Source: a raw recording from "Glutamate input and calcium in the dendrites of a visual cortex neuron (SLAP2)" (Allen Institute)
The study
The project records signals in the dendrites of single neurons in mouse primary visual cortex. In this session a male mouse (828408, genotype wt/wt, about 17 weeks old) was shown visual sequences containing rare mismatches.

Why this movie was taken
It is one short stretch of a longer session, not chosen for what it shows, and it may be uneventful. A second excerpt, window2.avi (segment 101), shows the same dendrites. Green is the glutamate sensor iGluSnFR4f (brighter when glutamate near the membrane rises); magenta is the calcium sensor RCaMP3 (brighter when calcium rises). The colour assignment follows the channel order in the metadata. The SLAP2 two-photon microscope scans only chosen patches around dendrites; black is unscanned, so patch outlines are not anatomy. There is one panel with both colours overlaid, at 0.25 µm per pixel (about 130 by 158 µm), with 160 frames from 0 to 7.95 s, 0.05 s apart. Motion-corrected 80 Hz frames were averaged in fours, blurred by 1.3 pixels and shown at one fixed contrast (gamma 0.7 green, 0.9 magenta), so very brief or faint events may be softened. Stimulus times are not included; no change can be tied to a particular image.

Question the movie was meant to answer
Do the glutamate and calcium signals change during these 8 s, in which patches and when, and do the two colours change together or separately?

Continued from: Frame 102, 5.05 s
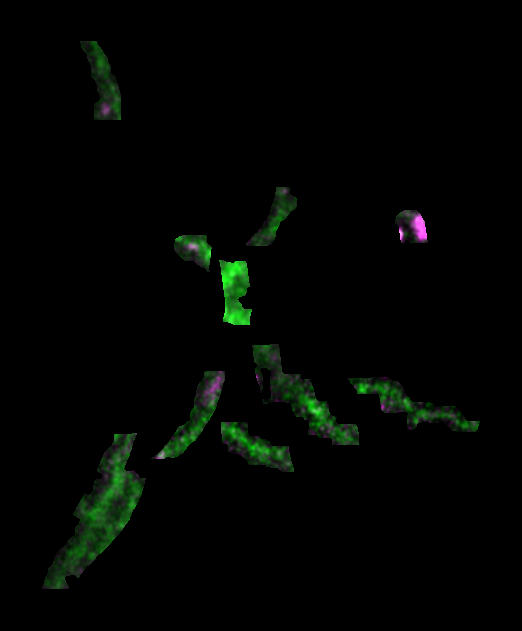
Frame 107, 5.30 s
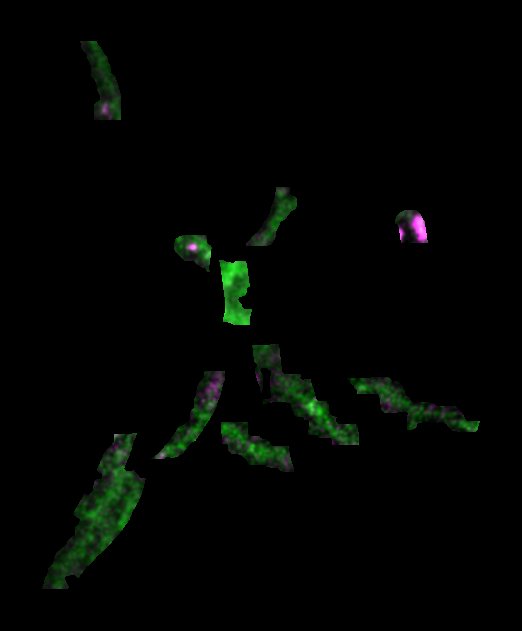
The neuron stays at baseline for another quarter second, with no RCaMP3 rise carried along its branches.

RCaMP3 in the compact spot beside the central segment is weak at 5.10 s, sharpens by 5.20 s, softens at 5.25 s and is sharp again at 5.30 s. The spot on the uppermost branch changes in the same direction at the last three times, but it is bright at 5.10 s when the compact spot is weak. Calcium and RCaMP3 would not normally fall and recover within 0.1 s, and the dendrite around each spot does not brighten, so calcium entry is unlikely; small shared shifts in focus can explain only part of this, and independent noise the rest.

The iGluSnFR4f-rich stretch midway along its branch loosens into a band by 5.20 s, then condenses at 5.30 s into a spot with a paler centre, as if RCaMP3 were slightly higher there too. Glutamate release with local calcium entry could look like this, but the similar pale spot at 2.05 s vanished within one frame, so only persistence would support it. A brief iGluSnFR4f spot in the large distal patch at 5.15 s does not last and is no more than flicker.

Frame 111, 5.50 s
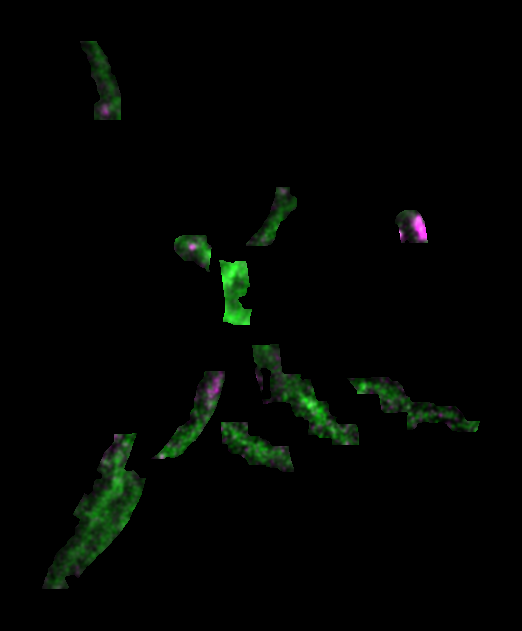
The branch with the iGluSnFR4f-rich stretch shows the strongest candidate so far for repeated glutamate input. At 5.35 s a compact spot about 1.5 µm across appears abruptly at a site slightly nearer the central segment, almost 90% above that site's usual level, and it stays about 50–75% above it through 5.50 s. A second spot lies just farther out, and at 5.50 s the two merge into a bright band with the whole stretch about 30% up. The sensor decays within tens of milliseconds, so one release cannot last four frames; repeated release at neighbouring synapses could. Sensor-rich spines alone would not appear so suddenly, although a slight shift along this bright dendrite could contribute.

Calcium does not clearly follow. The paler centre seen at 5.30 s has lost its RCaMP3 component by 5.35 s, and RCaMP3 at the new spot stays within its noise. No RCaMP3 rise is carried along the branches, so there is no sign of a spike burst.

In the next branch, RCaMP3 at the near end is within its usual range until a slight rise at 5.50 s, while the far tip varies separately. With no shared rise or smooth decay, independent flicker or slight movement still fits better than calcium spreading along the dendrite.

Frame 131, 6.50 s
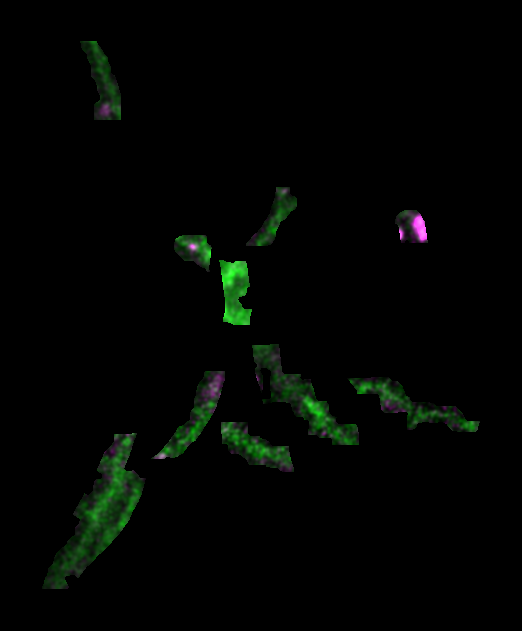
The neuron stays at baseline for another second: RCaMP3 does not rise across its branches together, so a sizeable spike burst is again unlikely.

The run of brightness at the glutamate candidate site ends quickly. iGluSnFR4f there is still about 55% up at 5.55 s and close to its usual level by 5.60 s, as expected if release stopped and the sensor decayed. A second episode follows slightly farther out along the same stretch: iGluSnFR4f is about 40–70% up from 6.05 to 6.20 s, and RCaMP3 at that site is about 40–75% up from 6.10 to 6.25 s before fading by 6.35 s. Glutamate followed by local calcium entry would give this order, and it lasts longer than earlier pale spots. RCaMP3 is so noisy at this small site, however, that the rise could still be chance.

RCaMP3 in the near end of the RCaMP3-rich branch is slightly raised from 5.50 to 5.65 s, falls below its usual level at 5.70–5.75 s and recovers by 5.80 s. That is not a single decay at the pace of calcium clearance, and the levels lie within the end's earlier range. The far tip does not follow it: iGluSnFR4f is strong there at 6.35 s with little extra RCaMP3, again at the patch edge.

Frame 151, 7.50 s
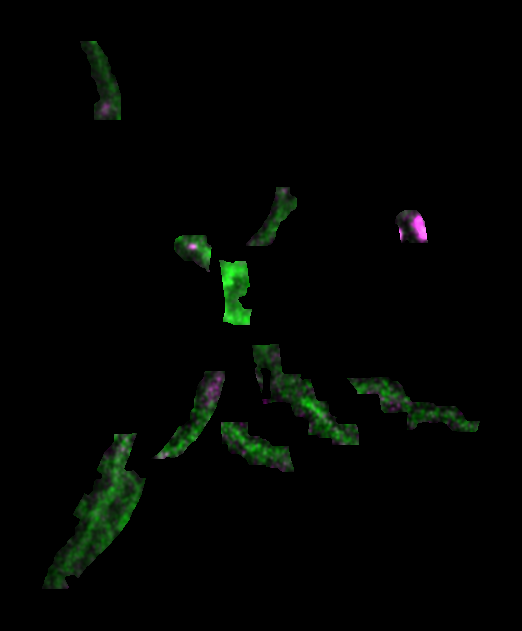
The neuron stays near baseline for another second. RCaMP3 does not rise across its branches together, so a sizeable spike burst is again unlikely.

The central segment brightens in both sensors from about 6.60 to 6.80 s, iGluSnFR4f by 7–11% and RCaMP3 by 6–9%, then returns to baseline by 7.00 s. Calcium and glutamate rising together at the cell's core could mean synaptic drive with some firing, but the two sensors change at the same time and the large distal patch and lower branches do not follow for long, so a slow focus shift is likelier.

The stretch midway along its branch is compact at 6.65 s and looser by 7.00 s. Its RCaMP3 is raised for most of 6.80 to 7.15 s, by up to 36%. This lasts long enough for calcium, but it begins from a low point, is uneven and coincides with falling rather than rising iGluSnFR4f, so it may be noise. The near end of the rightmost branch flickers without following the stretch closely. On the uppermost branch an iGluSnFR4f spot rises by about 70% at 7.35 s and has largely faded a frame later, which a brief release could produce.

RCaMP3 in the compact spot beside the central segment drops at 7.15 s and recovers by 7.35 s, while the spot on the uppermost branch does not clearly drop with it, so local movement or independent noise fits better than a shared focus shift there.

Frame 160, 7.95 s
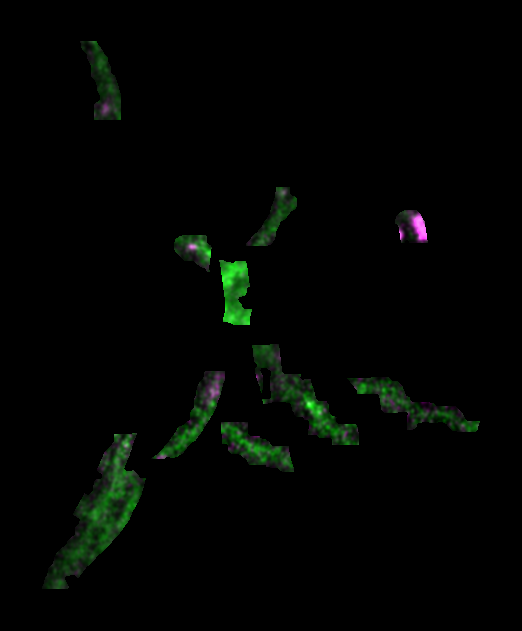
The neuron ends the movie at baseline: RCaMP3 again does not rise together across its branches, so no sizeable spike burst is evident in these 8 s.

RCaMP3 in the near end of the RCaMP3-rich branch sharpens at 7.70 s, when the far tip is also bright, then softens by 7.80 s. Calcium entry could do this, but the dendrite between them does not join and similar rises have come and gone, so fluctuation around a steady difference remains likelier.

The iGluSnFR4f-rich stretch midway along its branch is compact at 7.60 s, weak at 7.70 s and compact again at 7.95 s without matching RCaMP3. The rightmost branch's near end is bright at 7.60–7.65 s but does not condense at 7.95 s, so the two sites change separately.

Overall, a few sites gave credible brief glutamate signals, most cleanly the uppermost branch at 4.40 s and the stretch midway along its branch from 5.35 s. No RCaMP3 change rose clearly out of the noise, so any calcium response to these inputs was small or absent; the steady differences probably reflect sensor content or resting calcium, and single spikes and sparse release could be hidden.

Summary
Presynaptic axons release glutamate onto the neuron's dendrites, where iGluSnFR4f reports it. Synaptic currents, NMDA receptors and back-propagating spikes can then admit calcium, which RCaMP3 reports more slowly. Over these 8 s no RCaMP3 rise spread across branches and decayed as calcium should, so a sizeable spike burst is unlikely, though single spikes could be missed.

Steady differences dominated. The central segment stayed rich in iGluSnFR4f, and the isolated patch and compact spots stayed rich in RCaMP3. One lower branch kept more RCaMP3 near the central segment and more iGluSnFR4f farther out.

Two kinds of change lay on top. Much of the arbor brightened together, by up to 18% in both sensors, most clearly at 2.75–2.90 s, then fell below baseline at 2.95–3.00 s; smaller cases came at 1.85 and 2.30 s, and a dip at 4.80–4.90 s. The sensors changed together without a clear lag, and at 2.80 and 4.85 s the isolated patch went the other way, so slight movement in depth is the likeliest cause. Separately, a few sites brightened locally in iGluSnFR4f by 60–120% for two to five frames, as synaptic release would.

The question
Both signals change, but mostly in small fluctuations. The best glutamate candidates are the outer end of the uppermost branch (4.40–4.45 s), the stretch midway along its branch (2.90–2.95 s and 5.35–5.55 s) and the rightmost branch's outer end (3.10–3.30 s). The first, third and 5.35 s events last longer than chance reordering of the frames would usually give; no RCaMP3 event clearly does. Across patches the two sensors tend to brighten together with little lag (correlation about 0.65), probably movement. At the local sites iGluSnFR4f usually changed without clear RCaMP3. Possible joint changes at the rightmost branch (0.95 and 3.25–3.30 s) and midway along the stretch (6.05–6.30 s) are too noisy or too brief in RCaMP3 to prove coupling. Averaging may have hidden brief release.

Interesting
1. A spot about 1.5 µm across on the uppermost branch lit up at 4.40 s and largely faded within 0.1 s, with no RCaMP3 response. A synapse releasing once or a few times is my favoured reading, consistent with the sensor's 26 ms decay (PMC12904790). The second excerpt contains a still stronger local iGluSnFR4f rise, in the large distal patch. Unaveraged 80 Hz traces and stimulus times would test whether these inputs are visually driven.

2. iGluSnFR4f repeatedly brightens within one stretch midway along its branch, lasting about 0.25 s from 5.35 s. A cluster of active synapses is plausible; shifts over sensor-rich spines are the rival. Blocking presynaptic release, with movement in depth measured independently, would separate them.

3. One branch keeps opposite sensor gradients throughout: RCaMP3 is about 2.5 times stronger near the central segment, and iGluSnFR4f about 1.7 times stronger farther out. Resting calcium, dendrite volume or an overlapping process could explain it. The isolated patch has intense RCaMP3 beside a dark area and may be cytoplasm around another cell's nucleus; RCaMP3 carries a sequence used to keep sensors out of nuclei (PMC11093745). Much of it exceeds the display range, so its steadiness is uncertain. A z-stack with a cytoplasmic fill would help with both.

